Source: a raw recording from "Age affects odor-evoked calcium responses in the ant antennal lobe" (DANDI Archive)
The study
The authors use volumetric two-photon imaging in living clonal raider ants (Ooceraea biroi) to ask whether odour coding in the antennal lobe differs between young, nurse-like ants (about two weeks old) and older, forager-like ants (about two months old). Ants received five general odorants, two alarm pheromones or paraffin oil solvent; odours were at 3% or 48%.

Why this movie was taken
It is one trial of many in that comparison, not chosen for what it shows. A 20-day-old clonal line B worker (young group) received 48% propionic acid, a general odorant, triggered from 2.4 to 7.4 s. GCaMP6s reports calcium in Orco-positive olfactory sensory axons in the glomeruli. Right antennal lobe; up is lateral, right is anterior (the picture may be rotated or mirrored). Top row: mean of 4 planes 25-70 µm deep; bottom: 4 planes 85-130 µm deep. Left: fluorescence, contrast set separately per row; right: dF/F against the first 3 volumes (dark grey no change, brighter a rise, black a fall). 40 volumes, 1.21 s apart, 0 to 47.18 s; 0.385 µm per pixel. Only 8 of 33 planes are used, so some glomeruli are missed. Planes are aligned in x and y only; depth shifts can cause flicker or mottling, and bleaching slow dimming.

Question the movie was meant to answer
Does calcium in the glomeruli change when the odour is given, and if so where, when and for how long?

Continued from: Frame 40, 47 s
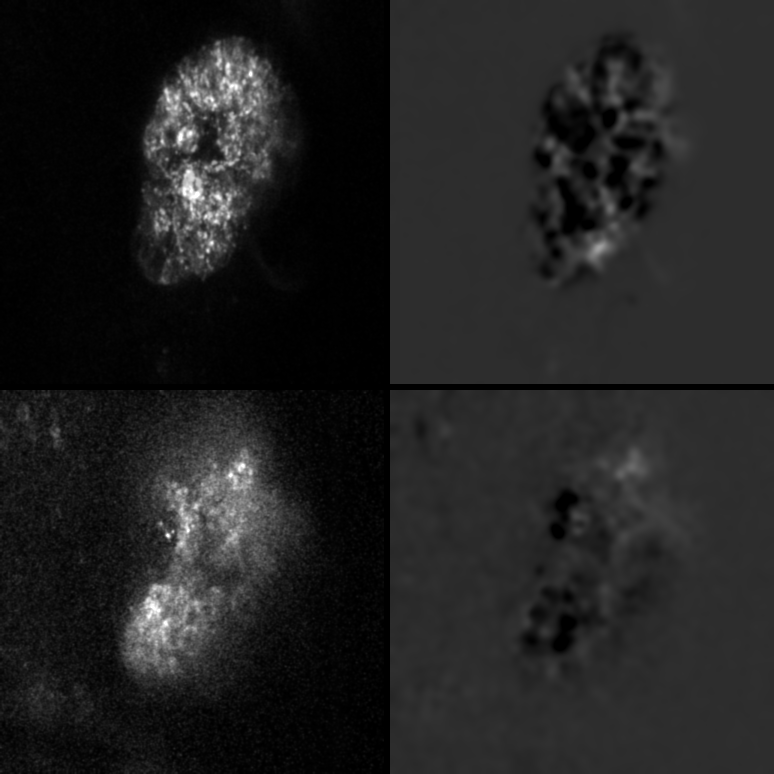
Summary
Orco-positive sensory neurons carry odour signals from the antenna into antennal-lobe glomeruli, where calcium entering their terminals brightens GCaMP6s. These axons stayed near baseline at 0-2 s, with mottled flicker. During delivery (2.4-7.4 s), superficial signal began to fall in the medial half of the lobe, and a lateral patch began to rise at about 5-6 s. By 15 s posterior and anterior compartments had also fallen by about 20%, while a bright cluster stayed near baseline. The lateral patch peaked almost 30% above baseline at about 16 s, then declined slowly to baseline by 45 s. The main posterior and medial falls persisted to 47 s; the anterior margin recovered from about 33 s. Two spots anterior to the medial patch brightened from 16 s and fluctuated.

Deep medial terminals also dimmed, while anterior-lateral terminals brightened mainly after 33 s, with abrupt reversals at 40 and 45 s. Superficial axon texture stayed close to baseline until an abrupt brain shift at 31 s, so displacement explains the late and deep changes better than the early superficial ones.

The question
Yes, probably, but mainly as a fall. The superficial medial fall began during delivery (clear at 8 s), and posterior compartments followed, levelling off at about 15 s. Compartments dimmed while keeping their texture, which favours lower calcium over movement. The lateral patch is the best candidate activation: it rose from 5-6 s, was clear at 11 s, peaked at 16 s and decayed over about half a minute. A second trial of this ant with the same odour gave closely matching maps from about 11 to 31 s; its 4-methyl-3-heptanone trial did not, although it shared the medial fall. Without a solvent trial of this ant, a response to the stimulus in general, or a repeatable movement it evokes, is not excluded. Changes after 31 s are mixed with motion, and activation in unused planes could be missed.

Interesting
1. The fall starts during delivery, spares a bright cluster (11 s) and lasts far longer than the odour. Propionic acid might suppress receptors, as some odours do in flies (PMC5676773), or interneurons might inhibit terminals; presynaptic GABA effects measured in flies act over seconds (PMC4994068), so they alone may not explain 40 s. Confidence is moderate that it is evoked, low on mechanism. Repeats alternating with paraffin oil, with a calcium-independent red marker, would test the first; antennal recordings and blocking GABA receptors would test the second.

2. Some terminals form rings or crescents, as in the deep medial group at 28 s. They may occupy glomerular rims; in honeybees, axons from one sensillum type branch mainly in the outer regions of glomeruli (PMC4148592). Confidence is low to moderate, since a ring could also be a bundle in cross-section. High-resolution stacks with synaptic and projection-neuron markers would tell.

3. The deep pattern at 40 s nearly recurs at 45 s, alongside changes outside the lobe. The brain may move between preferred positions through muscle contraction or haemolymph pumping. I am fairly sure of movement, but unsure of its cause or any rhythm. Faster imaging of a structural marker, while recording muscle and heart activity, could test this.

